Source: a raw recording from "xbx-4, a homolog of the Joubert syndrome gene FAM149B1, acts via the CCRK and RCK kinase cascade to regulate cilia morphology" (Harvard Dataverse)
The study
Xbx-4 is the worm homolog of the Joubert syndrome gene FAM149B1. The authors filmed GFP-tagged XBX-4 in sensory cilia of live worms, wild type or dyf-18 mutant (DYF-18 is the worm's CCRK kinase), to make kymographs and measure particle velocities.

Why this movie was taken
It is one of the wild-type recordings of the AWA olfactory neuron's cilia, in the head. The deposit includes recordings used for kymographs and others filed as not moving or discarded; which group this one belongs to is not stated, so movement should not be assumed. Grey is XBX-4::GFP, expressed from a gpa-4-derived AWA promoter (promoter and tag order inferred from the file name); dendrites and tissue autofluorescence may also appear. Single plane, one channel (488 nm), 287 frames 0.301 s apart, 0 to 86.0 s; full field 512 x 512 px, 0.133 µm per pixel. No stimulus is recorded; age, immobilisation and orientation are unknown. Frames are lightly smoothed, with fixed contrast (gamma 0.65; brightest spots may clip) and no bleach correction. The stack was probably motion-aligned, so shifting black edges and whole-image jumps or rotations can be artefacts.

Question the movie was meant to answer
Where is XBX-4::GFP in wild-type AWA cilia, and does any of it move along them during the recording; if so, in which direction and how fast?

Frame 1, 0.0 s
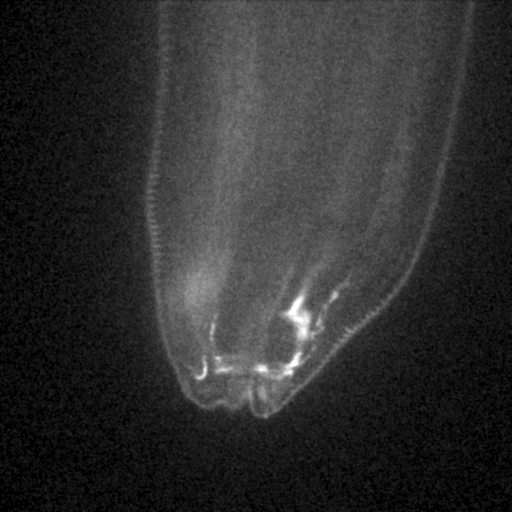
The cells being examined are the AWA olfactory neurons, a left-right pair that sends dendrites to the nose. Each dendrite ends in a single cilium that, in electron microscopy, fans into as many as 80 fine branches, wrapped by the amphid sheath glia and spreading into the lips dorsal and ventral to the amphid's own (PMC3965213); it carries odorant receptors such as the diacetyl receptor ODR-10. Cilia are built and maintained by intraflagellar transport (IFT): kinesin-2 motors carry cargo from base to tip and dynein returns it. DYF-18/CCRK belongs to a kinase pathway that shapes cilia in other studies (PMC9391949), so the recording asks whether XBX-4 travels along wild-type cilia or stays put.

At the start, XBX-4::GFP is strongly concentrated at the front of the head. The brightest, thickest pool lies roughly 13 µm behind the nose tip, where a fainter process, probably an AWA dendrite, reaches it from behind; I read it as the ciliary base with the first crowded branches. A beaded outermost branch runs backward alongside the dendrite from a small curl next to this base. Other segments continue forward, including a faint row of spots close to the body wall, curve across behind the mouth and reappear on the other side, probably branches of one or both AWA cilia, some leaving the focal plane. The cuticle outline and diffuse tissue glow are mostly autofluorescence. The beads could be moving particles, fixed accumulations or branch crossings; one frame cannot say.

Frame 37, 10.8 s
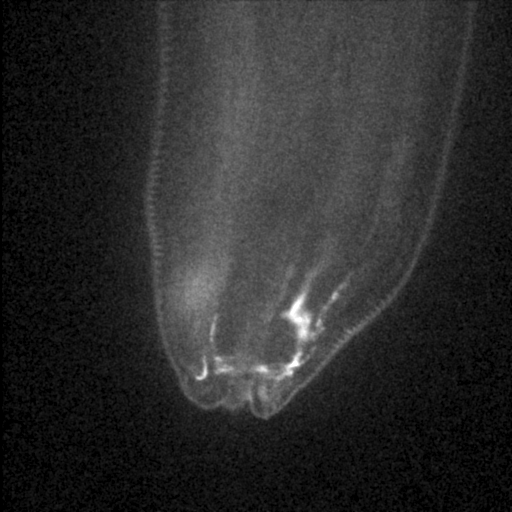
Over these 11 s the visible XBX-4::GFP stays where it was, so the bright pool and beads look like a standing population rather than particles in transit. The presumed ciliary base keeps its angled shape, and the beads on the outermost branch and in the band behind the mouth hold their positions. In other C. elegans cilia, IFT runs at roughly 0.5 µm/s near the base and more than 1 µm/s farther out (PMC9300729), so a particle carried throughout this interval would have covered about 5 to 10 µm or more. Followed along each branch at the full 0.3 s rate, the accumulations stay in straight, unmoving lines and no sloping track crosses between them.

The main bead on the outermost branch dims by about 8%, the same as the surrounding tissue glow, so bleaching is enough to explain it. The spot behind the mouth dims slightly more, about 13%, in place; a small focus change or exchange of protein could account for the difference. XBX-4 is probably retained at the base and at branch points or membrane folds, although transport carried by particles much fainter than the bead would still be hidden.

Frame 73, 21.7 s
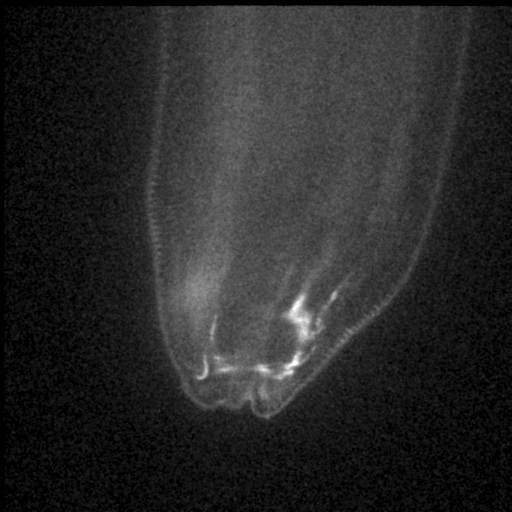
The AWA neurons keep their XBX-4::GFP in the same places for a second 11 s interval, which strengthens the reading of a largely retained population. The presumed ciliary base, the main bead on the outermost branch and the hooked segment on the opposite side of the mouth all persist without net travel. The faint strand linking the two brighter stretches of the band behind the mouth is weak at both ends of the interval and does not strengthen, so XBX-4 is not filling that stretch.

The clearest change is at the far, backward end of the outermost branch, which loses roughly 40% of its contrast against the tissue glow while the bead beside it holds steady. XBX-4 leaving that end could do this, but no spot is seen arriving at the bead or moving past it. From about 17 s the aligned image's empty border also shifts, as if the whole head slid some 0.7 µm along its axis, so part of the branch tilting out of focus is more likely.

At typical IFT speeds a particle would shift only about 0.15 to 0.4 µm between successive frames, short enough to follow. None can be followed along these branches, so there is no direction or speed to report.

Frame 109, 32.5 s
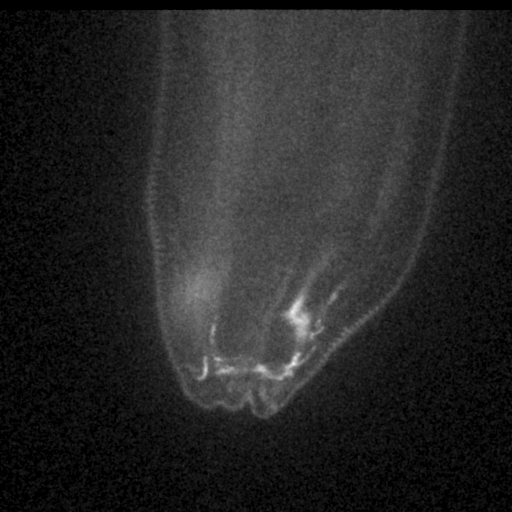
The AWA cilia keep most of their XBX-4::GFP in place for a third interval, so by 32.5 s the main accumulations have lasted about half a minute without net travel. Until about 30 s they barely change.

Then, within about two seconds, several sites on the cilium change together. The bead on the outermost branch dims by about a tenth and stands out about a fifth less, the stretch of branch between it and the curl weakens, and the bright corner where the band begins dims by about a tenth, as does the presumed base more slightly. At the same moment the strand between the band's two stretches begins to strengthen. The curl and the hooked segment across the mouth hardly change. Motor-driven delivery would reach sites many micrometres apart one after another, with a front passing along the branches, and none is seen. The head also begins to slide along its axis just then, judging from the shifting border of the aligned images. A sudden small change of focus therefore explains the losses and the gain better than XBX-4 moving from one branch to another. No transport direction or speed can be read here.

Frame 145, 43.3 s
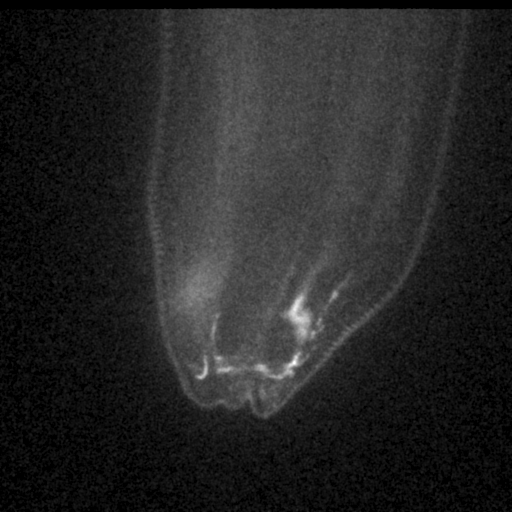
The AWA cilia still hold their main XBX-4::GFP accumulations in place, now for more than 43 s. The presumed base keeps its angled form and the outermost-branch bead stays put.

The strand joining the band's two stretches is strongest at about 34 to 35 s, close to twice its earlier contrast, then settles a little lower. The outermost bead stays weak until about 40 s and then partly recovers, with the thin branch behind it. The faint row of spots between the curl and the band loses about a third of its contrast but can still be made out. The curl and the second, fainter strand of the band keep their strength. These sites rise and fall out of step with one another along the cilium, without a directional sequence, while the head sits about 1.3 µm from its starting position and then begins to return, so focus or tilt probably explains most of it.

Retention by membrane or ciliary scaffolds would fit such lasting pools, but so would continual exchange of molecules at fixed sites: steady fluorescence does not show that individual molecules are immobile. The process behind the hooked segment gives a weak hint of backward-running streaks near 0.8 µm/s, barely above what noise produces among the many stretches examined, so I would not call it transport.

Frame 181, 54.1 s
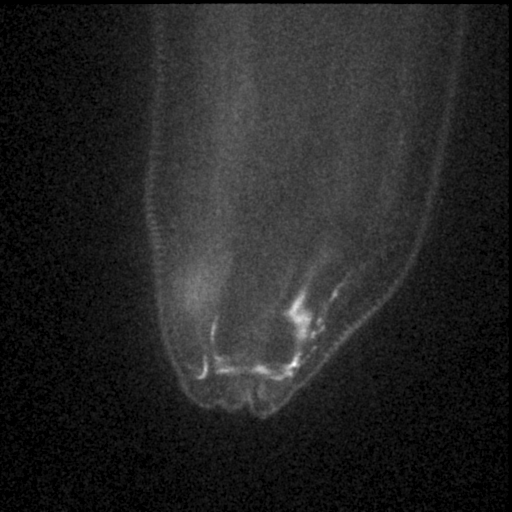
The AWA cilia retain their main XBX-4::GFP pools for a fifth interval, now about 54 s in all, again with no net travel. The presumed base, the curl beside it and the hooked segment across the mouth keep their positions.

What becomes clearer is the outermost branch. From about 50 s the stretch between its bead and the curl gains contrast, as do its far backward end, the curl and the process behind the hooked segment. These sites lie on both sides of the mouth and brighten over the same few seconds, rather than as a front spreading from the base. The head meanwhile slides back about 0.7 µm toward its starting position, so the branches probably return to focus. The faint row of XBX-4 spots between the curl and the band, present since the start, strengthens only slightly. It probably marks a fine branch carrying XBX-4 in lasting patches, roughly parallel to the body wall.

No spot can be followed from one patch to the next, so there is still no direction or speed. Particles much fainter than the bead remain possible.

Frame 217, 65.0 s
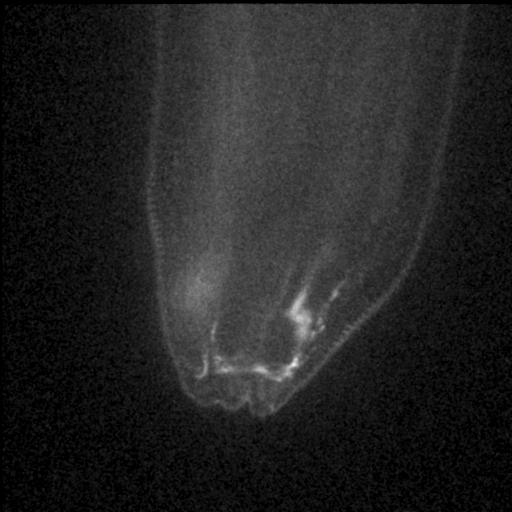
The AWA cilia keep their principal XBX-4::GFP pools in place for a sixth interval, so retention at the presumed base, in the band behind the mouth and in the outermost-branch bead now spans about 65 s.

The faint row of XBX-4 spots between the curl and the band also persists. Single frames lose it in noise, but averaging neighbouring frames shows it at nearly unchanged strength at 65.0 s, without its spots moving toward either end. Even the weakest resolved patches are therefore standing ones.

Two sites lose more than the tissue glow does: the hooked segment across the mouth and the presumed base, each by roughly a tenth relative to it. GFP may simply bleach faster than the autofluorescence, or both sites may be leaving focus, since the head again slides about half a micrometre and returns. XBX-4 leaving these pools is possible, but no spot departs from either. No direction or speed can be given.

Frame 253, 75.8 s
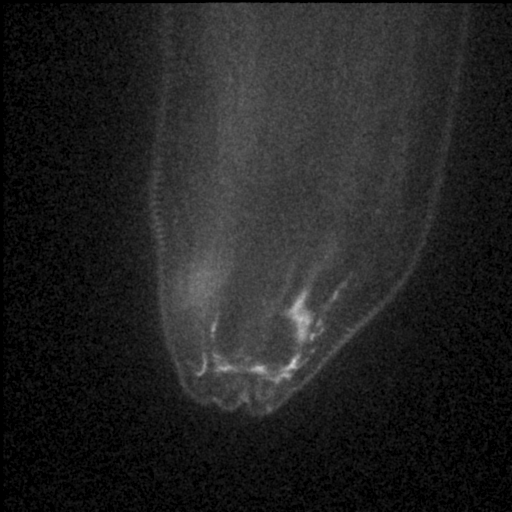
The nose itself now shifts around the AWA cilia, while the main XBX-4::GFP pools stay with their tissue. From about 65 s the lips move sideways by some 0.2 to 0.3 µm, the hooked segment and the cuticle beside it draw back by a similar amount, and the ridges on that cuticle soften. The worm is probably rolling or bending its nose slightly. The band behind the mouth slides the same way as the lips by up to about 0.2 µm; this is tissue movement of roughly 0.02 µm/s, far below IFT, rather than XBX-4 travelling along a cilium. The presumed base holds still to within about 0.1 µm, as expected if the images were aligned on it.

The hooked segment keeps dimming, and the bead on the outermost branch stands out about a fifth less by 75.8 s, while the branch remains traceable behind it. XBX-4 spreading out of the bead could produce this, but no spot is seen leaving it and the branch between bead and curl does not brighten, so loss of focus as the nose turns is likelier. The faint spots between the curl and the band persist, and the process behind the hook changes little. No particle can be followed, so there is no direction or speed.

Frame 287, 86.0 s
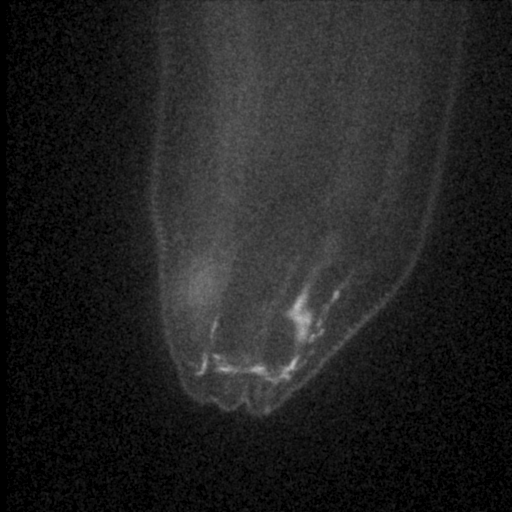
The AWA cilia keep their main XBX-4::GFP pools to the end of the recording, so the presumed base and the band behind the mouth have lasted 86 s without net travel along the cilia.

On the outermost branch, the compact bead becomes distinct again from about 81 s, at its old site and at close to its starting contrast against the tissue, with no spot seen moving in to form it. The stretch between bead and curl brightens in the same few seconds instead of giving up signal, so XBX-4 had probably not spread from the bead into the branch and back; the branch more likely returned to focus. The faint spots between the curl and the band remain, and the process behind the hooked segment fades slightly. The nose keeps the altered pose it took up earlier.

Overall, XBX-4 is concentrated at the presumed base and in patches along the branches, probably retained there or in balanced exchange. The bead and the tissue glow have each dimmed by about 36%, as bleaching would do. Followed frame by frame along the main branches, XBX-4 shows no convincing directed movement, so no direction or speed can be given; transport by particles much fainter than the bead remains possible.

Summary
AWA's cilium, at the dendrite ending, fans into fine branches that, in other work, carry odorant receptors, with IFT moving cargo between base and tips. Here XBX-4::GFP occupies a bright angled pool, probably the ciliary base and first branches, a beaded branch running back beside the dendrite, and thinner patches continuing forward, behind the mouth and on its other side. From 0 to 86.0 s these pools persist without net travel along the cilia, which suggests retention or balanced exchange at fixed sites. Even the faint row of spots beside the band persists throughout.

Two episodes stand out, and both are probably movement of the head. Between about 30 and 34 s the outermost bead, the band's corner and the base dim together while a strand of the band brightens, as the head slides along its axis. From about 65 s the lips and the cuticle across the mouth shift by a few tenths of a micrometre, and the band slides with them. The outermost bead fades at 32 s, partly recovers, fades again by 75.8 s and returns from about 81 s, always at the same site. Tissue glow and bead both dim by about 36% overall, as bleaching would do.

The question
On location the answer is fairly clear: XBX-4::GFP concentrates at the presumed AWA base and in uneven patches along presumed branches, with much weaker signal in the probable dendrite. The frames at 0.0, 21.7, 43.3, 65.0 and 86.0 s all show this. Cell side and ciliary subregion remain inferred, without a second marker.

On movement, kymographs from all 287 frames along the main branches show only standing lines, with no convincing directed signal at IFT speeds in either direction, so I can give no direction or speed. Artificial spots a tenth as bright as the outermost bead, one every 5 s at 0.8 µm/s, would have been detected on the branches tested. One process, behind the hooked segment, gives a weak hint of backward streaks near 0.8 µm/s between about 30 and 45 s, too close to noise to count. Fainter or rarer transport, or transport out of the focal plane, is not excluded.

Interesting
1. XBX-4 drops sharply from the presumed base to the process behind it. A ciliary gate or local anchoring could keep it there, but two other wild-type recordings show a bright process behind the base, so here the dendrite may simply leave the focal plane, or expression may differ. Confidence: moderate for the contrast in this worm, low for the cause. Test: co-image a transition-zone marker and a soluble or membrane fluorophore in z-stacks, and compare ratios.

2. The patches along the branches, such as the outermost bead, stay at the same sites even after fading. They could be XBX-4 docking sites, or swellings, crossings and branches turning along the optical axis. Another wild-type recording has similar beaded strands running back beside the dendrite. Confidence: fairly high that the sites are stable, low that they are specialised. Test: volumetric imaging with membrane and tubulin markers, plus FRAP of single patches to separate retention from exchange.

3. Labelled processes lie on both sides of the mouth, but only one bright base is visible. Electron microscopy shows a single AWA cilium spreading into dorsal and ventral lips (PMC3965213), so one fan seen partly from the side could span the nose; otherwise the second base is out of focus. Confidence: low. Test: z-stacks with differently labelled left and right AWA.

